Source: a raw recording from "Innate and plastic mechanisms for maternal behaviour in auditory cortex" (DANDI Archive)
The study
Isolated mouse pups emit ultrasonic distress calls, and virgin females can learn to retrieve them while co-housed with a mother and litter. The authors imaged calcium in excitatory or inhibitory neurons of female auditory cortex during tones, recorded pup calls and calls morphed in tempo, to ask how much of the cortex's sensitivity to calls is innate and how experience and oxytocin shape it.

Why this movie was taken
It is one of many recordings, collected to compare responses across animals, cell types and sounds. Mouse EV122 (C57BL/6) is a pup-experienced, co-housed virgin; right auditory cortex, in vivo. Prototypical calls (those with the most common interval between syllables) were played; the session label appears to list three, 71b, j6a and 61f. Two-photon imaging of a calcium indicator (name not recorded) in excitatory neurons; cells brighten as calcium rises with firing. One grey panel, fixed contrast, 0.256 s per frame, 58.62 s; an excerpt (raw frames 190-423 of 1220). A five-frame running mean (1.3 s) and slight spatial smoothing blur fast events; flickering grain is photon noise. Motion and bleaching are uncorrected. Scale and sound times are not recorded, so no change can be tied to a call. The clip was not chosen for its content and may be uneventful.

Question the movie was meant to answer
Do excitatory neurons in this field change in brightness during the session, which ones, when and for how long?

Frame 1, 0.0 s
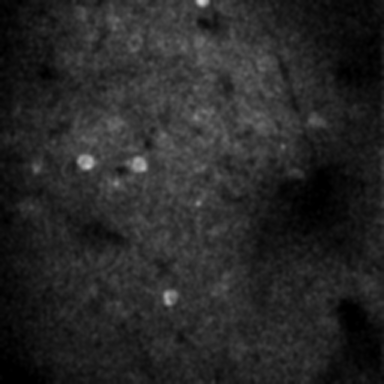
This is a sheet of excitatory (presumably pyramidal) neurons in the auditory cortex of a virgin female that has lived with a mother and litter. Sound-driven input from thalamus and neighbouring cortical cells depolarises these neurons; when they spike, voltage-gated channels admit calcium, the indicator binds it and the soma brightens, then fades over a second or so as pumps clear it. In general, superficial auditory cortex fires sparsely, so each call should recruit only some cells. The experiment asks which neurons prototypical pup calls recruit after pup experience.

At this moment most of the population appears quiet: the somata barely stand out from the neuropil, the felt of dendrites and axons that gives the diffuse glow. One dim cell shows a ring of labelled cytoplasm around a darker nucleus, the usual look of a resting cell that excludes indicator from its nucleus. Four somata are much brighter, a neighbouring pair, one solitary cell and one cut by the field's edge. They may be firing, but steady brightness could equally mean heavy expression or chronically raised calcium; only change over time will separate these. The dark streak and broad dark patches are probably blood vessels, which carry no indicator and shadow the tissue beneath.

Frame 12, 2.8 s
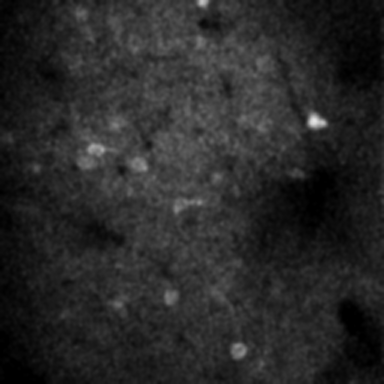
Activity passes from one small set of neurons to another, as expected if this layer fires sparsely and its cells take turns. Three of the four bright somata are losing calcium. The left cell of the pair falls most, mainly between 0.5 and 1.5 s, while its partner and the solitary lower soma dim less. Part of their brightness was therefore a recent transient, probably decaying as pumps clear calcium after a burst. The cell at the field's edge barely changes, so high baseline remains possible there.

Meanwhile a cell beside the thin vessel climbs from about 1.0 s, peaks near 2.0 s and keeps most of its calcium to 2.8 s, suggesting repeated spikes rather than one. From about 2 s a ring-shaped soma next to the fading left cell, a soma far below the solitary one and a bent mid-field neurite brighten together. Spikes invading dendrites could fill these processes. Vessels hold position, arguing against sideways movement.

The neuropil also brightens by several per cent over this last second, most around the far-below soma. Such signals pool the activity of many axons, dendrites and synapses (shown in visual cortex, PMC5519560), so shared input probably recruits this group.

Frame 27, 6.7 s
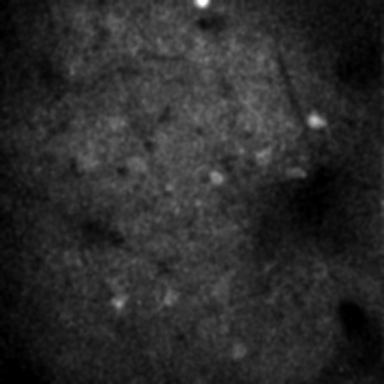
The co-active group falls quiet, and then the wider network surges. The bent neurite, the far-below soma and the ring-shaped soma peak within about half a second of one another, between 3.1 and 3.6 s, and a small body beside the solitary lower soma follows near 4.1 s. The ring-shaped soma decays to near background by about 6 s, probably as pumps clear calcium after a short burst; the far-below soma needs until about 6 s to lose half, so its firing probably lasted longer.

The field-edge cell brightens sharply from 3.3 s, peaks near 5 s and has only begun to ease by 6.7 s, so a constant high baseline no longer explains it; sustained firing is likelier. The cell beside the vessel also stays high, easing slowly with a small second rise near 5 s.

Between 5.6 and 6.7 s the neuropil brightens by about 10% across the field, most between the vessel and the large dark patch. A small mid-field soma, one nearer the vessel and the body beside the lower soma gain calcium with it, so a wave of shared input is likely. The brighter background also hides faint resting cells; a slight depth change could add to this, but the tissue barely moves sideways.

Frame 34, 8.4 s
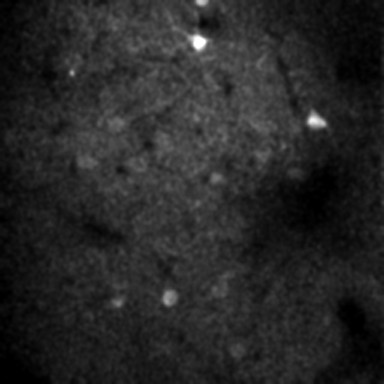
Firing passes to a new excitatory neuron, just inside the field from the edge cell. It is absent at 7.7 s, faint at 7.9 s and among the brightest by 8.4 s, with a fine process glowing too, probably because spikes or strong input also raise calcium in its dendrites. The running mean stretches this rise, so a rapid burst could underlie it. The cell beside the vessel dims slightly until about 7.4 s, then climbs again alongside the newcomer, as expected if fresh spikes arrive before its calcium clears. Shared input could drive both, but one coincidence cannot show that.

The edge cell finally loses calcium, so its firing probably slackened, and the small mid-field soma and the body beside the lower soma decay from about 7 s. The solitary lower soma roughly doubles its brightness over its surroundings between 7.2 and 7.9 s and becomes a bright disc; the tissue keeps its lateral position, so firing is likely. The neuropil surge subsides by about 8 s, just as the newcomer rises, so this recruitment looks sparse and separate from that wave.

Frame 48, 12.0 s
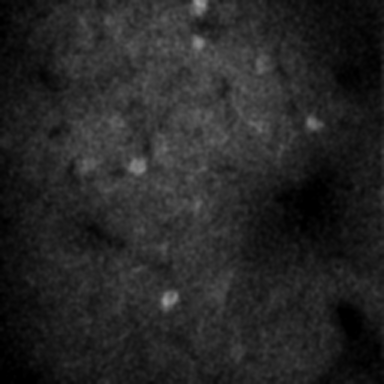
The two neurons that dominated the last interval wind down while others take over. The cell beside the vessel is brightest near 9.0 s and then loses calcium steadily. The newcomer near the edge stays intense until about 10 s, then falls, and its process fades. Declines lasting a few seconds suggest that firing tapered off while pumps cleared calcium, rather than stopping at once.

Meanwhile the right cell of the pair that was bright at 0 s climbs gradually from about 10 s and is a distinct disc by 11.5 s. Its left partner stays dim, so this is probably cell-specific firing building up over several spikes. The lower soma dims until about 9.7 s, then brightens again by 11.5 s, consistent with renewed firing.

From about 11.5 s the tissue starts to slide sideways; at 12.0 s the thin vessel's shadow blurs and the edge cell shows more of its body, so movement probably exaggerates the final drop in the two fading cells. Their decline began earlier, however, and the neuropil shows no surge.

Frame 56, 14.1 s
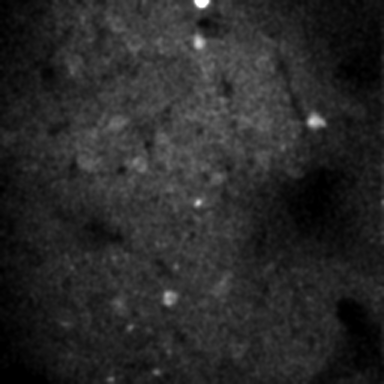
The tissue slides sideways by about a quarter of a soma's width near 12.3 s and returns by about 13.5 s, so these changes cannot be read simply as a new round of firing. The cell beside the vessel dims until about 12.5 s, then recovers by 13.8–14.1 s to more than its level just before the slide. The edge cell, its inner neighbour and a small mid-field body brighten on nearly the same schedule. Shared synaptic drive could recruit these excitatory neurons together, but the thin vessel sharpens at the same time, and small dark gaps and bright puncta, perhaps cut processes, appear across the neuropil, so depth probably changed as well.

The edge cell is the best candidate for real firing: with the tissue back in place it is more than twice as bright by 14.1 s as it was at 11 s. The inner neighbour regains less than it had before the slide, so for it the return into view may be enough. The pair's right cell fades to a faint ring, through calcium clearance, loss of focus or both. The lower soma weakens only slightly. The neuropil brightens as the slide ends, through movement, rising input or both.

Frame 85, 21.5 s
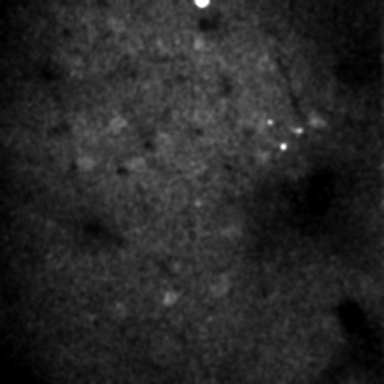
A broad surge of network activity gives way to intense calcium in three compact spots beside the thin vessel. The neuropil brightens by about 10% on the vessel's side of the field near 14.8 s and by a similar amount on the far side near 16.5 s, then fades by about 18 s. On the vessel's side the small mid-field soma, the soma between vessel and dark patch and one at that patch's rim rise with it, as at 6.7 s, so shared input probably recruits much the same neighbourhood again.

The three spots, much smaller than somata, rise together from about 16.4 s, are intense at 17.9 and 18.9 s and fade by 20.2 s, the lowest most slowly. They are most likely branches of one neuron's dendrite crossing the imaging plane. A burst spreading back from an unseen soma, or a dendritic calcium spike, could open calcium channels in all branches at once; separate cells sharing input remain possible. The vessel stays similarly sharp while they fade, so clearance is likelier than refocusing.

A small body above the lower soma flares near 16 s, and the left cell of the original pair fires again, peaking near 18.2 s. The vessel-side cell and the edge cell's inner neighbour lose most of their calcium by 17.9 s. The edge cell stays saturated, implying sustained high calcium but hiding any modulation.

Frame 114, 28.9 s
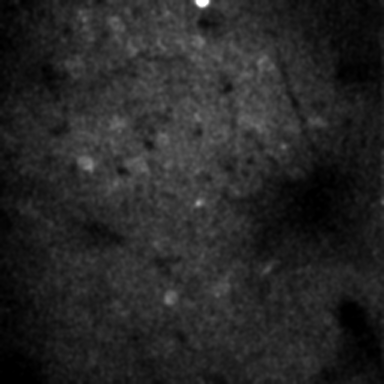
Firing in this sheet drops to a low level, broken by brief events. The clearest is the left cell of the original pair: it stays dim through 26.4 s, fills to a bright disc by 27.6 s and is already losing calcium at 28.9 s. A short burst followed by clearance is likely, because its right partner barely changes, which argues against refocusing.

The far-below soma brightens near 24.1 s and fades by about 25 s. It does not act alone: the body beside the lower soma, the bent mid-field neurite and, weakly, the ring-shaped soma next to the pair rise and fall within the same second. These were co-active near 3.3 s, the tissue holds its lateral position, and the neuropil around the far-below soma brightens slightly, so this is probably a weak recall of the same group by shared input.

The three presumed dendritic spots lose calcium unevenly: the upper is gone by 22.8 s, while the lowest lingers faintly to the end. Branches may differ in calcium load or clearance, or may belong to different cells. A mid-field spot stays active from 22.8 s, briefly with a beaded process, probably a dendrite or axon. The lower soma fluctuates modestly and the edge cell stays saturated.

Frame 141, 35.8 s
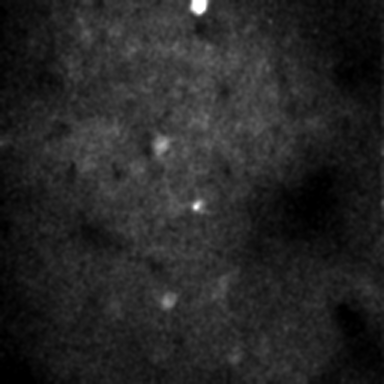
Several excitatory neurons fire brief, separate bursts, then a familiar group brightens together. The right cell of the original pair fills with calcium by 30.2 s while its left partner dims, then decays over several seconds, as expected if firing tapered off. The lower soma also brightens at 30.2 s. The tissue slides sideways between about 31.2 and 32.5 s; a mid-field soma emerges then, and a cell near the far-below soma shows only during the slide, so movement may have exposed that one. The mid-field soma stays bright to about 34 s, after the tissue has returned, which favours firing.

Near 34.8 s the far-below soma, the body beside the lower soma, the ring-shaped soma next to the pair and the mid-field neurite are bright together, as near 3.3 and 24.1 s. All rise around 34 s while the vessel is sharp, and the neuropil gains about 6%, so shared input is likelier than refocusing.

By 35.8 s the vessel vanishes and more of the saturated edge cell shows, because the tissue has slid again, by about a quarter of a soma's width. The mid-field soma and spot that now look intense, and the group's rapid fading, cannot be attributed to calcium alone.

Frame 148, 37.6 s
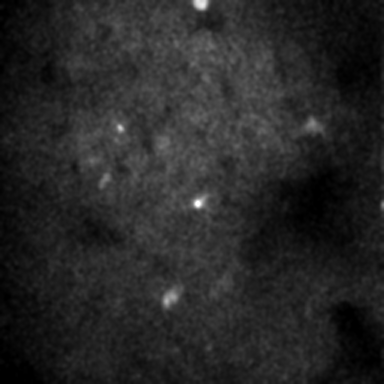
The vessel-side cell probably begins firing again, beside the large dark patch. Its roughly triangular soma is faint at 36.9 s and still gaining calcium at 37.6 s, and short processes at its corners also glow. It lies where the cell beside the thin vessel was active earlier, so this is probably that neuron rather than a new recruit. The largest sideways slide has ended by 36.9 s, which favours spiking, though the view is not fully stable.

Other changes follow the tissue more than the cells. The mid-field soma's intense phase came and went with the slide, and by 37.1 s it is a faint ring. Two small profiles on the far side of that soma appear at 36.3 s, are strongest at 36.9 s and fade by about 38 s; they occupy only about three original frames, so processes briefly carried into view explain them better than co-active dendrites. The lower soma looks elongated from 36.9 s because one displaced view of the same cell is blended in.

The mid-field spot stays intense through the slide and after it, with a short process attached, which suggests sustained calcium in a neurite. The edge cell's visible part no longer looks fully saturated, through partial loss from view or declining calcium.

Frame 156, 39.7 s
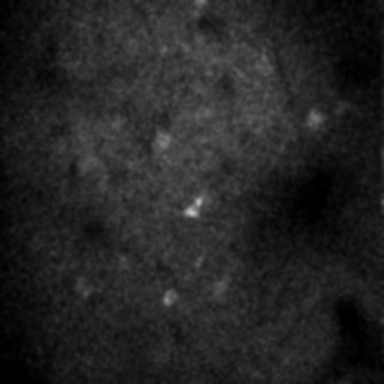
The tissue is still moving, so little here can be credited to new firing. The thin vessel reappears from 38.4 s as the two small far-side profiles and the second lobe of the lower soma disappear; that lobe was probably a displaced view of the same cell.

The edge cell fades steadily after 38.1 s and is faint by 39.4 s. The tissue then lies sideways about where it did when this cell was saturated, so sliding out of view is not enough: its long calcium elevation has probably ended, the plane has left its body, or both.

The mid-field spot is one compact profile until 38.4 s and shows two touching lobes from 38.7 to 39.7 s. The second lobe arrives abruptly and keeps constant strength for exactly the length of one averaging window, so it comes from a single original frame in which this bright process was displaced or cut at another depth. It is not evidence for a branch. Calcium in the part still in view dips by 39.7 s but remains raised.

The vessel-side cell loses its corner processes and becomes a rounded disc, as expected when the plane moves through a pyramidal cell body, and stays moderately bright. Faint somata and a beaded neurite near the lower soma emerge by 39.7 s, through refocusing, weak activity or both.

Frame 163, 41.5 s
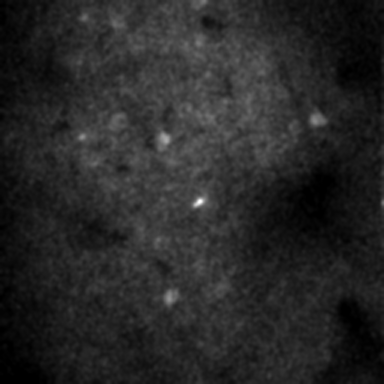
Little clear new firing appears in this sheet; slow settling of the tissue probably accounts for most of what changes. The beaded neurite and faint somata near the lower soma fade, while another ring-shaped soma and small dark gaps emerge. The vessel-side cell becomes triangular again, supporting the idea that its disc and triangle are two levels through one neuron. The edge cell stays faint, although the tissue has returned to nearly its earlier lateral position.

The mid-field neurite keeps high calcium. It is a single profile again by 39.9 s, recovers from its dip, lengthens by 41.0 s and then holds, so movement may be revealing more of it.

A mid-field soma fills from a ring to a brighter, compact profile by 41.2 s, through weak firing, refocusing or both. The lower soma stays nearly steady. The neuropil, at its dimmest near 40 s, begins to brighten toward 41.5 s, which could be returning input or a better focus.

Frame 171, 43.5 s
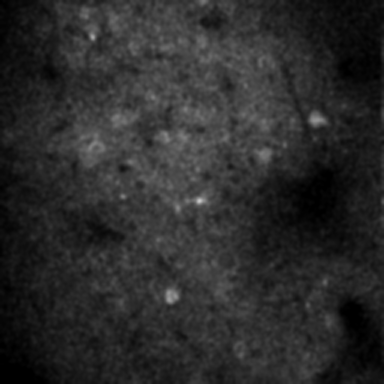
Network activity probably picks up in this sheet. The neuropil brightens by about 10% between 41.0 and 42.2 s. With it a soma between the thin vessel and the large dark patch rises from nothing to its peak by 42.5 s, as it did in the surges near 6.7 and 15 s. The vessel-side cell gains calcium until about 42.5 s and the lower soma until about 42.8 s, each by roughly a third. The thin vessel sharpens by 42.2 s, so a depth change may contribute, but the lateral position is fairly stable and the same cell has now joined three surges, which favours shared input.

The mid-field soma shrinks from a compact profile to a crescent and keeps dimming to a faint ring while the vessel stays sharp, so calcium clearance may contribute. The mid-field neurite contracts to a spot by 42.2 s and dims through 43.3 s, which could be its long calcium elevation finally subsiding. By 43.5 s a faint strand runs from it toward a second spot, supporting a continuous dendrite or axon. Two other small spots come and go, either brief calcium events in neurites or processes crossing the plane.

At 43.5 s ring-shaped somata emerge in separate places: either resting cells carried into view or cells beginning to fire.

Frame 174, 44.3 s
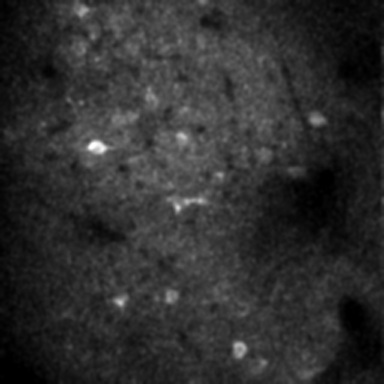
A wave of shared input probably sweeps this sheet, the strongest so far. The neuropil brightens by nearly a fifth between 43.0 and 44.3 s, most around the far-below soma and away from the vessel, and a familiar group of excitatory neurons rises with it. The ring-shaped soma next to the pair turns from a faint ring at 43.5 s into a brilliant disc by 44.3 s without moving, with a fine process also lit, so a burst of spikes is likely. The far-below soma and the body beside the lower soma rise on the same schedule, and their faint rings at 43.5 s were probably the first sign of it; allowing for averaging, all may have started within a frame or two.

In the mid-field neurite, the original spot changes little as the second brightens and the strand between them strengthens, which supports one continuous process.

The same cells and neurite were active together near 3.3, 24.1 and 34.8 s, the last three events about ten seconds apart. The vessel-side cell flattens and a second thin dark streak sharpens, so depth may change slightly, but refocusing would not readily brighten neuropil across the field while the tissue stays laterally still. Recruitment of one ensemble is the likelier reading.

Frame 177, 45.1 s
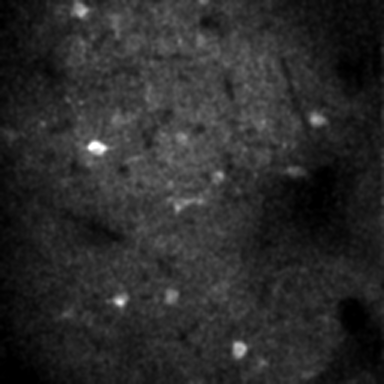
The network surge subsides while the recruited somata keep their calcium high. The neuropil loses more than half of its extra brightness by 45.1 s, as expected if the input volley was brief. The ring-shaped soma next to the pair peaks near 44.5–44.8 s and stays near saturation with its process still faintly lit. The body beside the lower soma gains calcium, and the far-below soma fills toward a disc. Somatic calcium therefore outlasts the neuropil signal, through continued spiking or slower clearance from a larger cell body. The plane sliding toward the far-below cell's cap could add to its change from ring to disc.

The small mid-field soma and the soma at the dark patch's rim also brighten, peaking near 44.8 s, so the recruitment reaches cells beyond the familiar group.

The mid-field neurite loses signal along its whole length, with both spots and the strand dimming in place. That fits calcium clearance through one connected process. Several faint mid-field somata dim on the same schedule, in step with the neuropil. The thin vessel stays sharp, which argues against a large focus shift, so falling network drive explains these declines better than movement.

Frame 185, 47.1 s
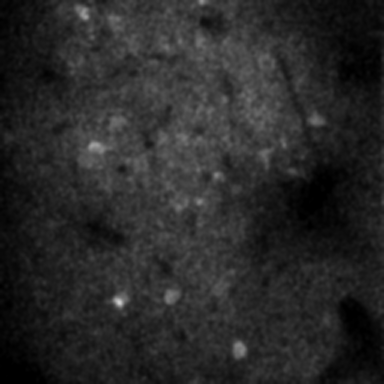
The synchronous group comes apart as its cells shed calcium at different rates, with the neuropil already near baseline by about 46 s. The ring-shaped soma next to the pair stays near saturation until about 45.8 s, then falls, fastest after 46.3 s, probably as firing stops and pumps clear calcium. The body beside the lower soma stays bright, while the far-below soma dims modestly. Shared input may have recruited them, but it did not set a common end to their activity.

A mid-field soma that had dipped brightens again from 45.3 s, holds until 46.3 s and has nearly vanished by 47.1 s. A second short burst is plausible, but this spans little more than one averaging window, so a momentary exposure by movement would look similar.

The mid-field neurite's strand fades until only its two spots remain. By 47.1 s, however, the second dark streak has blurred, a faint soma shows below the fading cell and a branched profile appears near the thin vessel. A depth shift may therefore exaggerate the late declines.

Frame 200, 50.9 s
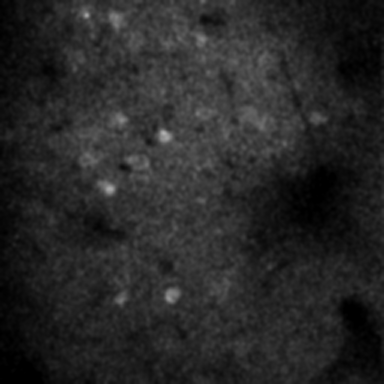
A new pair of excitatory neurons takes over as the earlier synchronous group falls quiet. Neither neuron stands out at 47.6 s, yet both are bright by 48.4 s: the compact mid-field soma seen between 32 and 42 s, and a triangular, pyramidal-looking soma with short processes also lit. They rise in step, so bursts driven by shared input could raise calcium in both. A small body at the field's margin starts slightly earlier and peaks near 48.4 s. The thin vessel thins and blurs over the same step, so movement may have helped expose them. The pair stays bright as it sharpens again by 50.2 s, which favours sustained firing, then dims by 50.9 s. The triangular cell also loses its lower process, through clearance, refocusing or both.

In the old group, the ring-shaped soma is almost gone by 47.6 s, while the far-below soma and the body beside the lower soma fade over one to two seconds, as slow calcium clearance would produce. The lower soma brightens markedly by about 50.2 s, probably from renewed firing. The right cell of the original pair appears as a ring as the vessel sharpens, so refocusing explains it equally well. The neuropil stays near baseline, so this recruitment looks sparse, unlike the surge near 44 s.

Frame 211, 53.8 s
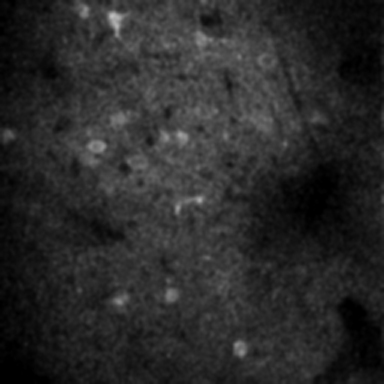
The recurring ensemble brightens again as the previous pair falls quiet. Between 53.2 and 53.8 s calcium rises in the ring-shaped soma next to the pair that saturated near 44.3 s and in the far-below soma, with a smaller gain in the body beside the lower soma. The mid-field neurite regains its strand too, though one of its spots had already lit up by 52.0 s. A pyramidal-looking soma at the field's edge joins slightly earlier, by 53.2 s, with a process glowing. The neuropil brightens by about 5% with them and is still rising, so shared input probably drives the group.

The same set was active near 3.3, 24.1, 34.8 and 44.3 s, so the last four recurrences come about ten seconds apart. Regularly spaced sounds or an internal rhythm could set that interval; no sound times are known. The thin vessel and second dark streak sharpen in the same step, so some depth change remains possible. However, the group has now appeared at several different lateral positions of the tissue, twice before any slow drift, which makes periodic return to one plane an unlikely full explanation.

The earlier pair dims gradually from 50.9 s, as slow clearance would produce. The pair's right cell, a ring near them, peaks weakly around 52.2 s, and a cell at the far margin near 52.5 s, while the lower soma also declines.

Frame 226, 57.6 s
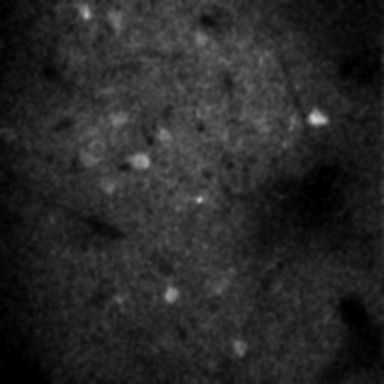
The ensemble's surge passes and other excitatory neurons take over. The neuropil peaks near 54.3 s, about 9% above its usual level, and is back near baseline by about 55.5 s. The ring-shaped soma next to the pair and the far-below soma gain calcium until 54.5–55.0 s, then dim over the next second or two, as expected when brief firing ends and pumps clear calcium. The mid-field neurite fades sooner, and by 57.6 s only one spot stands out again.

The vessel-side cell rises from faint at 55.0 s to bright at 55.8 s and keeps its triangular profile bright through 57.6 s, suggesting continued spiking. The right cell of the original pair, beside a small dark gap, fills more gradually, from a ring near 55.8 s to a disc by 57.6 s, while faint somata nearby change little; accumulating spikes fit this better than refocusing. The lower soma more than doubles its brightness over its surroundings, peaking around 56.6–56.8 s.

In a close mid-field pair, one cell fades as its neighbour brightens between 55.0 and 55.8 s. The second dark streak blurs then, so a depth shift may contribute to the handover. With the neuropil low again, these later events look like sparse, cell-specific firing.

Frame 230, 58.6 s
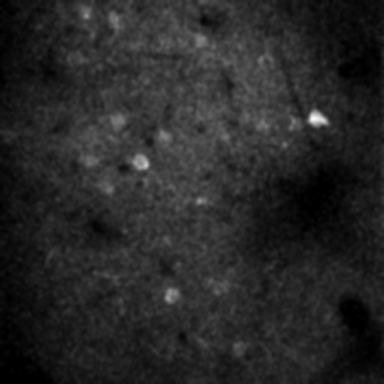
Two excitatory neurons keep gaining calcium as the clip ends, while a small tissue shift accounts for some of the rest. The vessel-side cell stays triangular and brightens further throughout, so it has now held high calcium for nearly three seconds, as repeated spiking would produce.

The pair's right cell, beside the small dark gap, changes from a disc to a ring with a brighter rim by 58.6 s, and the lower soma becomes more ring-like too. Nuclei opening up in both cells at once, while the thin vessel sharpens and faint curved processes appear, suggests that the plane has moved toward their centres. The right cell nevertheless ends at its brightest, so raised cytoplasmic calcium from continued firing remains likely.

The mid-field spot, the far-below soma and a soma near the field's edge dim gradually, through clearance, refocusing or both. The neuropil shows no surge, so activity in these last moments looks sparse.

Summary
Excitatory neurons convert synaptic drive into spikes, spikes admit calcium, and pumps then clear it. In this sheet small sets of cells take turns, and several times the whole neuropil brightens with them: modestly near 3 and 34.8 s, by roughly 10% near 6.7, 15–16.5, 42 and 54.3 s, and by nearly 20% near 44.3 s. One group recurs near 3.3, 24.1 (weakly), 34.8, 44.5 and 54.5 s: the ring-shaped soma next to the initial pair, the far-below soma, the body beside the lower soma and the bent mid-field neurite. Other cells fire on their own schedules. The pair's left cell is bright at 0, 18.2 and 27.6 s; its right partner at 0, 11.5, 30.2 and 52 s and again at the end. The vessel-side cell is active at about 1–16 s, 37–46 s and from 55 s. The edge cell is bright near 5 s and from 13.8 to about 38 s. Three presumed dendritic branches flare near 18–19 s. Sideways slides near 12.3, 32 and 35.8 s and unsteady tissue until about 41 s make changes there ambiguous.

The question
Partly answered. Some excitatory neurons very probably change calcium. The best cases are the pair's left cell, which falls at 0.5–1.5 s and fires again at 18.2 and 27.6 s while its partner stays steady; the recurring group, with the ring-shaped soma bright about 44–46 s (45.1 s frame); and the vessel-side cell, bright for nearly three seconds at the end (58.6 s frame). The lower soma stays visible but roughly doubles its brightness several times. Most events last about one to four seconds at half height, though averaging by 1.3 s stretches brief ones. Exact onsets and the number of active cells remain uncertain, and no response can be assigned to a call.

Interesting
1. A recurring ensemble fires with a neuropil surge, the last four times about ten seconds apart. Its members start within about a second of one another and at different tissue positions, and the same cells also brighten together in another recording of this animal and field made with morphed calls. Neuropil signals pool many axons, dendrites and synapses (PMC5519560), so shared input is likely; whether calls or internal state time it is unknown. Confidence: moderate to high that they are co-active, low on the cause. Test with sound times and a calcium-insensitive second label.

2. A mid-field neurite appears repeatedly in nearly the same place, as spots joined by a strand, and lights up with this ensemble. One of its spots is also bright alone, at about 35–43 s. It may belong to a member whose soma is out of plane, or show local dendritic calcium. Confidence: moderate that it is one process, low on mechanism. Test by tracing it in a z-stack and imaging soma and neurite together.

3. The edge cell holds high calcium for about 24 s, far longer than most cells, but its earlier rise and fall near 5 s and its fading after 38 s argue against a fixed high baseline. It could be firing persistently, overexpressing indicator or unhealthy, and a depth change may have helped end it; saturation hides its modulation. Confidence: low. Test with unsaturated imaging, targeted electrical recording and repeat sessions.

